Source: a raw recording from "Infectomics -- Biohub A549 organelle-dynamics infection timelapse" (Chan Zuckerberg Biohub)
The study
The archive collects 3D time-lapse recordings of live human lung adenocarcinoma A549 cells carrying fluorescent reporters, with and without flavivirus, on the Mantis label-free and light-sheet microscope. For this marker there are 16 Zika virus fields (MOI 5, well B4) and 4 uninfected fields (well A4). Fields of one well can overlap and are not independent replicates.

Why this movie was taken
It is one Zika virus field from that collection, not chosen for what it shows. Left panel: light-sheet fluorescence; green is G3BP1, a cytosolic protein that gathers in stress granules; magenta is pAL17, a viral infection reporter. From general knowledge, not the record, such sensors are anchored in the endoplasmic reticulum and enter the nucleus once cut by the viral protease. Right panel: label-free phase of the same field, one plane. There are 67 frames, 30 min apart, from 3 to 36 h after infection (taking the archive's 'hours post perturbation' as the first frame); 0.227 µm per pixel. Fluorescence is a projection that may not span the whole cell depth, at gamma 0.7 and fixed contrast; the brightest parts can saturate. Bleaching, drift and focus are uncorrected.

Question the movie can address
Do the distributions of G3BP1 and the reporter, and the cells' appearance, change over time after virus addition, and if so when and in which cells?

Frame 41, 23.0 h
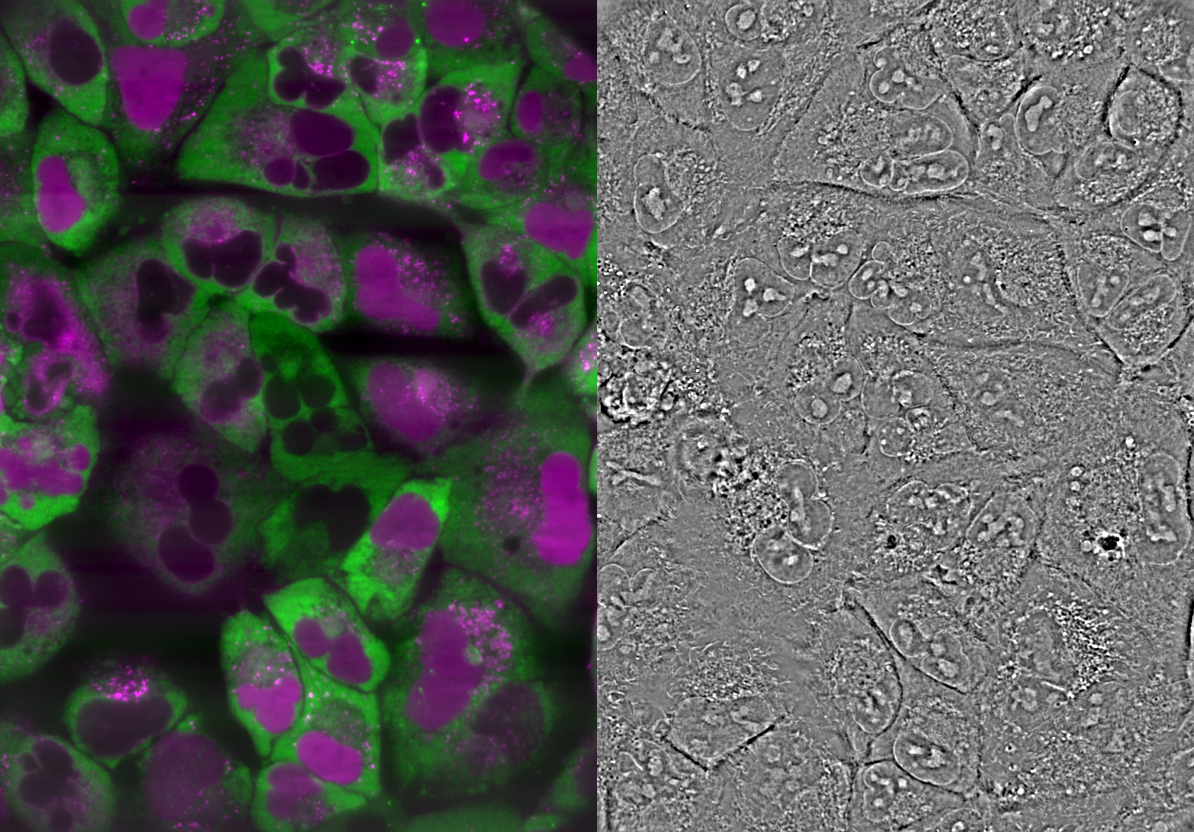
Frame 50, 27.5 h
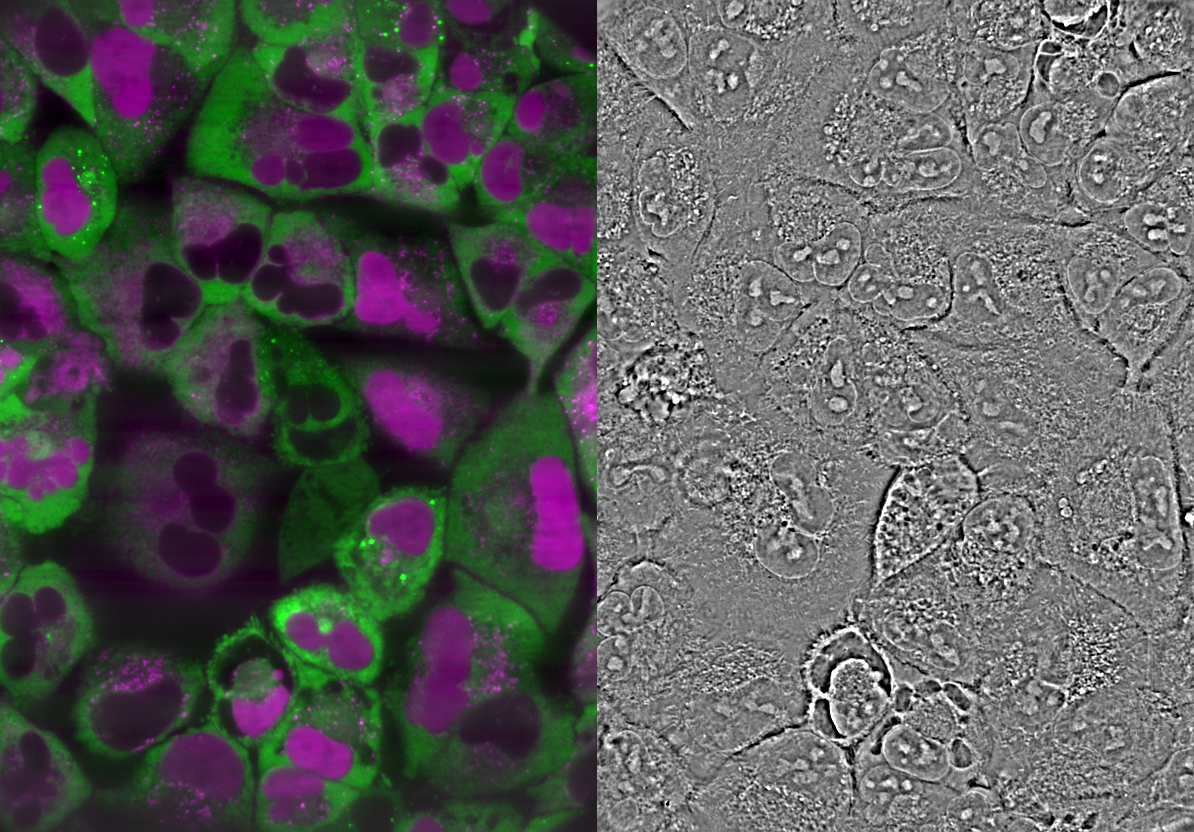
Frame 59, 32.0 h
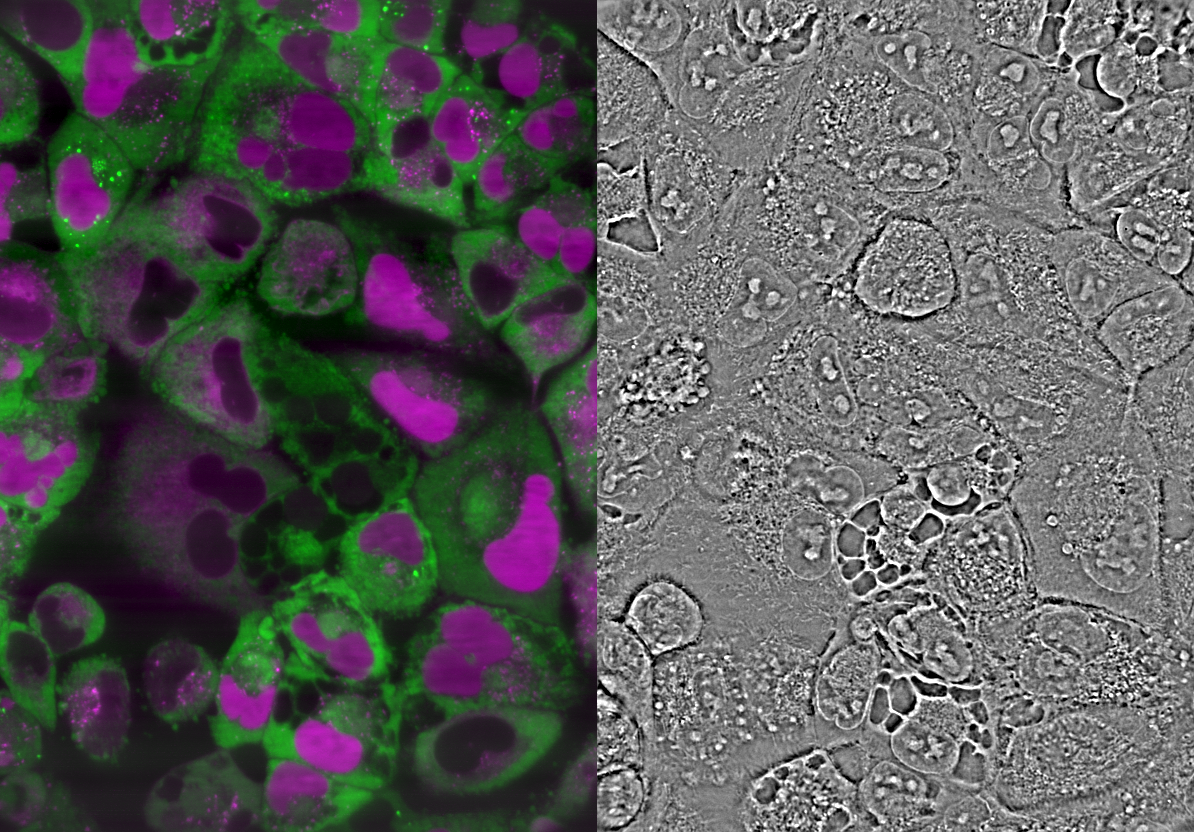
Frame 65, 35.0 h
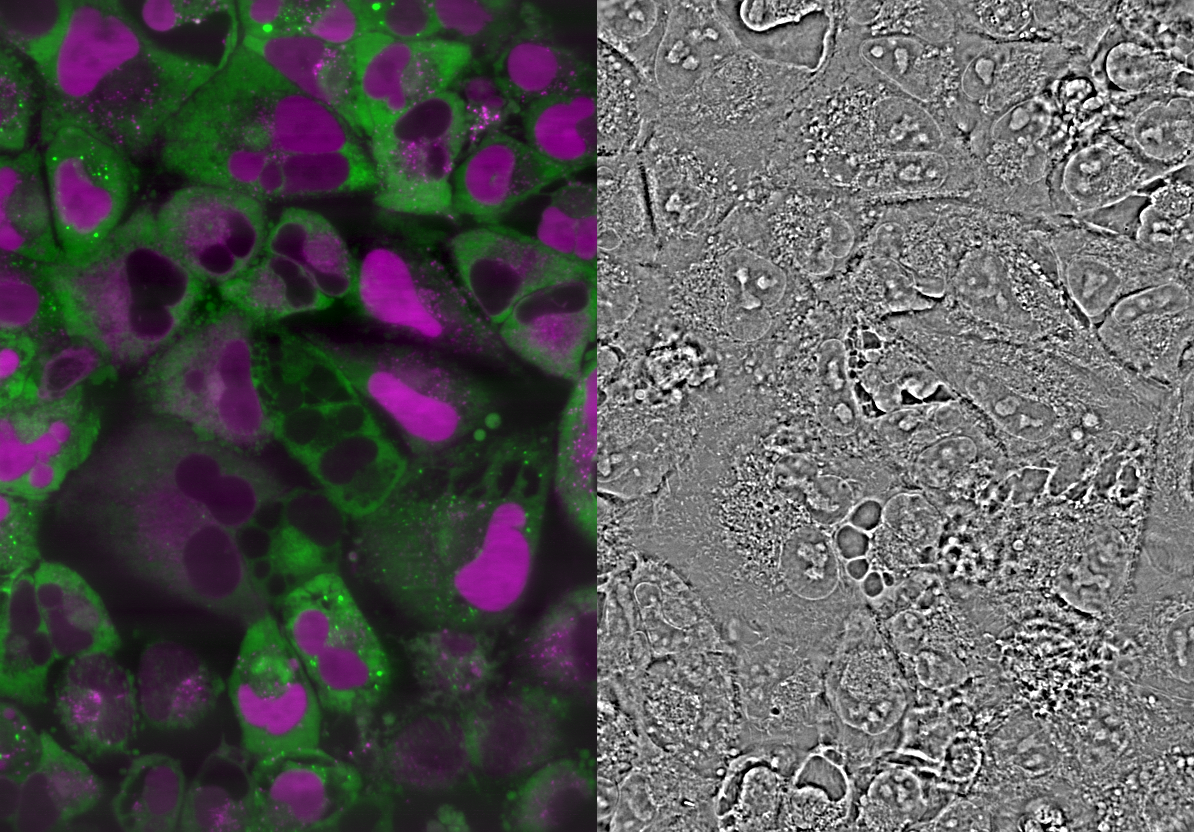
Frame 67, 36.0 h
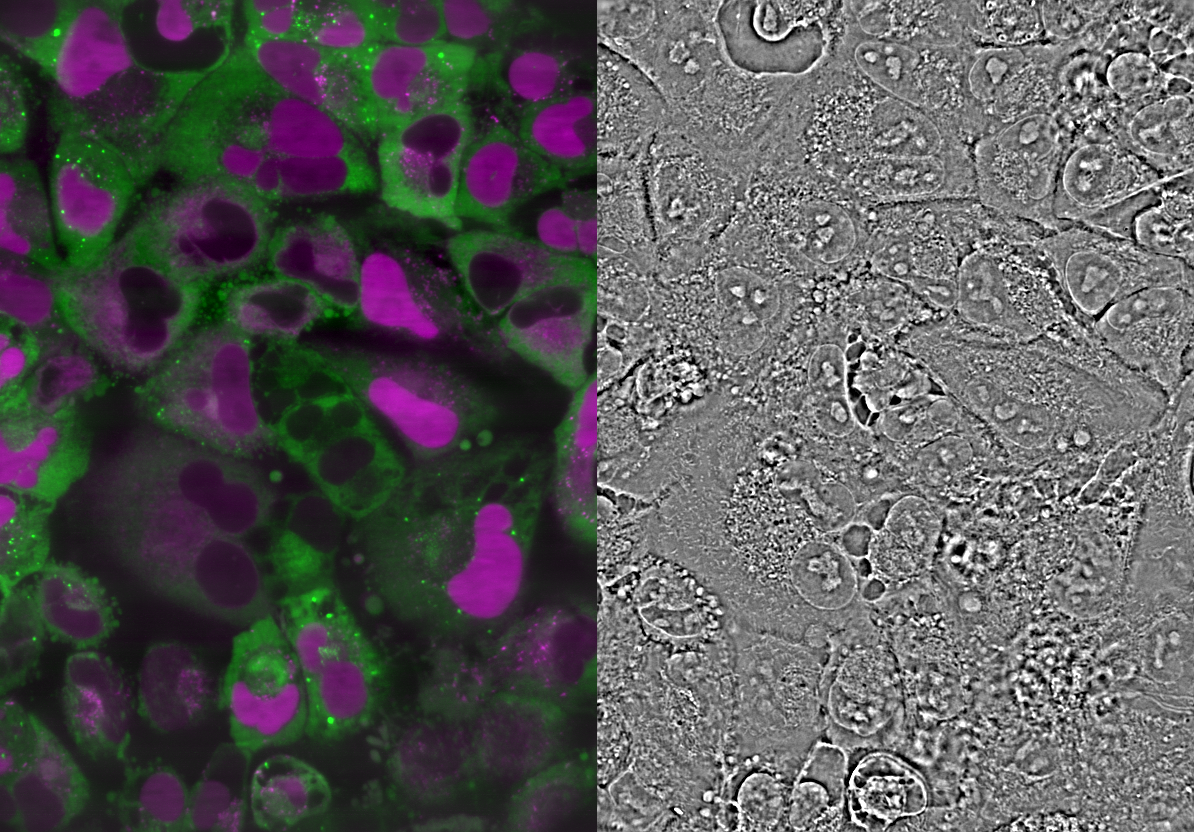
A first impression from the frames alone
G3BP1 builds a smooth juxtanuclear cloud, distinct from foci, in a protease-positive cell. Seen: after the transient foci clear, the right-edge cell gains a diffuse, rounded G3BP1-rich patch beside its nucleus. It is faint at about 25.5 h, clear from 27.5 h, strongest at 30-34 h, and gone or dim by 35-36 h. The nucleus becomes kidney-shaped around that side. The binucleate lower-cluster cell has a bright body between its nuclei at 26.5-28 h. The notes follow foci but not this structure. Known: flaviviruses build perinuclear ER replication factories, and G3BP1 can associate with viral RNA and capsid. Inference: G3BP1 may be drawn into or held around a viral factory as foci disappear, a second G3BP1 state. A centrosome/Golgi zone, local cell thickness or an ageing aggregate could look similar.

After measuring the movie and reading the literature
Stress-granule protein fills a body beside infected nuclei
Late in Zika infection four cells that were followed gathered the stress-granule protein G3BP1 into a large body beside the nucleus; in one of them the spot had earlier held less of it than the rest of the cell, and later halved in brightness within 30 minutes.

What is missing comes first. No viral, ER, aggresome or volume label was recorded, so what the body is and why it forms are untested. The only automatic comparison with uninfected cells did not show an infected excess (zones above 1.5: about 6 of 165 infected, 14 of 89 uninfected). That proxy misses clouds and includes neighbours, so absence from controls rests on looking, unblinded, at two movies of one well.

What is seen is clear. The large right-edge cell builds a G3BP1-rich body beside its nucleus. Phase shows the place beforehand: a round, fine-textured zone ringed by vesicles. At 22.5-24.5 h it held less G3BP1 than the cytosol (0.70-0.80), crossed over at 25.0 h, reached about 2.3-2.5 at 30-31 h, stayed high to 34.5 h, and halved in brightness by 35.0 h. The nucleus became more indented meanwhile.

The first reader's timing needs correcting. Foci peaked near 21.5 h and 25.5-26 h, and the cloud began with the second burst and outlasted it. Small foci returned as it collapsed in an already vacuolating cell. Nor is it always distinct from foci: in movie 2001 granules merged into a round body, and in movie 1000 a patch compacted and brightened. Four followed cells built a body; the poor-to-rich switch was measured in 1 of 4 and the collapse in 1 of 4, the other three persisting. By eye such bodies occur in all four Zika movies and neither uninfected one.

Could the projection produce it? In part. It may not span the cell, and single-frame dips of 25-30% occur. A body leaving the imaged depth could mimic collapse, though the cell's nuclear reporter and the field stayed steady at that step. Thickness alone fits poorly: the zone was G3BP1-poor while reporter-rich, and G3BP1 rose as reporter fell; but late reporter excess (1.35-1.6) allows some contribution.

The position matches the one-sided cluster of Zika replication vesicles with aggresome features in A549 cells; that it is this structure is inference. A plain aggresome in a dying cell is the main rival, especially for the three persistent bodies.

The record has no paper. The nearest paper opened already shows G3BP1 with Zika dsRNA in fixed cells; another found no enrichment at 24 h in RNase L-knockout A549 cells. What remains new is a live sequence in one cell, not found in the open-collection searches made.

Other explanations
- Pure aggresome or dying-cell aggregate trapping G3BP1 (about 0.3). For: late, juxtanuclear; 3 of 4 bodies persist to the end; vacuolation in the main cell. Against: main-cell cloud is smooth and halves in 30 min.
- Large stress granule or merged foci (about 0.12). For: onset with a foci burst (1 of 1 counted); granules merge in 2001. Against: main-cell cloud is ~10 µm wide, smooth, and persists after the foci.
- Thickness, focus or limited projection depth (about 0.06 as whole cause; a part is possible). For: no volume marker; reporter in the main zone stays 1.35-1.6 times cytosol late; unexplained single-frame dips of about 25-30%. Against: the zone was G3BP1-poor while its reporter ratio was about 2-2.5; G3BP1 then rose as reporter fell.
- Normal Golgi/centrosome zone or bleed-through (about 0.02). Against: none seen by eye in uninfected movies; green rises while magenta falls.

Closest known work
Nearest: PMC6613768 (passages opened), J Virol 2019: in fixed Zika-infected cells G3BP1, diffuse in mock, strongly colocalises with dsRNA, partly with NS5, and is isolated with replication complexes. Same: G3BP1 at Zika replication sites. Left as new: a live time course, measured in one cell, of a juxtanuclear zone going from G3BP1-poor to G3BP1-rich and losing it again.
- PMC10830107 (passages opened), Sci Adv 2024: A549 RNase L-knockout cells at 24 h; ~10% of Zika cells have stress granules; G3BP1 not enriched in viral replication organelles. Opposite result, at one earlier time and in a modified line.
- PMC13288479 (passages opened), J Virol 2026: Zika and West Nile vesicles cluster on one side of the A549 nucleus at the MTOC with ubiquitin, HDAC6 and a vimentin cage. Explains the zone; G3BP1 used only as a stress-granule marker for West Nile in the passages read.
- PMC10754076 (passages opened), Adv Sci 2023: live Zika ER compartments merging beside the nucleus; no returned passage mentioned G3BP.
- PMC12282152 (abstract only): an arterivirus recruits G3BP1 to replication sites.
- PMC4054376 (tick-borne encephalitis virus, TIA-1): could not be opened.

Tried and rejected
- Two automatic blob detectors were unspecific: 257 and 317 tracks in the main movie, mostly cell rims and bright cells, many before 20 h; output was cut before the controls, so no infected/uninfected comparison came from them.
- Zone proxy (peak of cytoplasmic reporter) at 30.5 h: medians 0.76, 0.76, 0.75, 0.74 in Zika and 0.84, 0.84 in uninfected; above 1.5 in 2, 6, 0, 7% and 14, 17%; maxima 1.74, 1.64, 1.45, 3.48 and 2.44, 2.31. At 7 h, maxima up to 5.2. It goes against an infected excess, but loses the zone once the reporter is nuclear and its ring takes in neighbours, so it cannot decide.
- Tracks in other movies include wrong positions and foci: early frames, and the 2001 lower cell before about 29 h. The 1000 cell dips to 1.58 at 24.5 h. These rings may also include neighbours.
- The uninfected check is a visual, unblinded look at contact sheets and one late frame. Tiny bright marks beside a few uninfected nuclei were not counted as bodies.
- 'Cloud forms only after foci clear': rejected. Field-wide focus shift as cause of the collapse: not supported.
- Not run: volume normalisation, 3D stacks, per-cell count with N, foci counts in other cells, lineage or overlap check between fields.

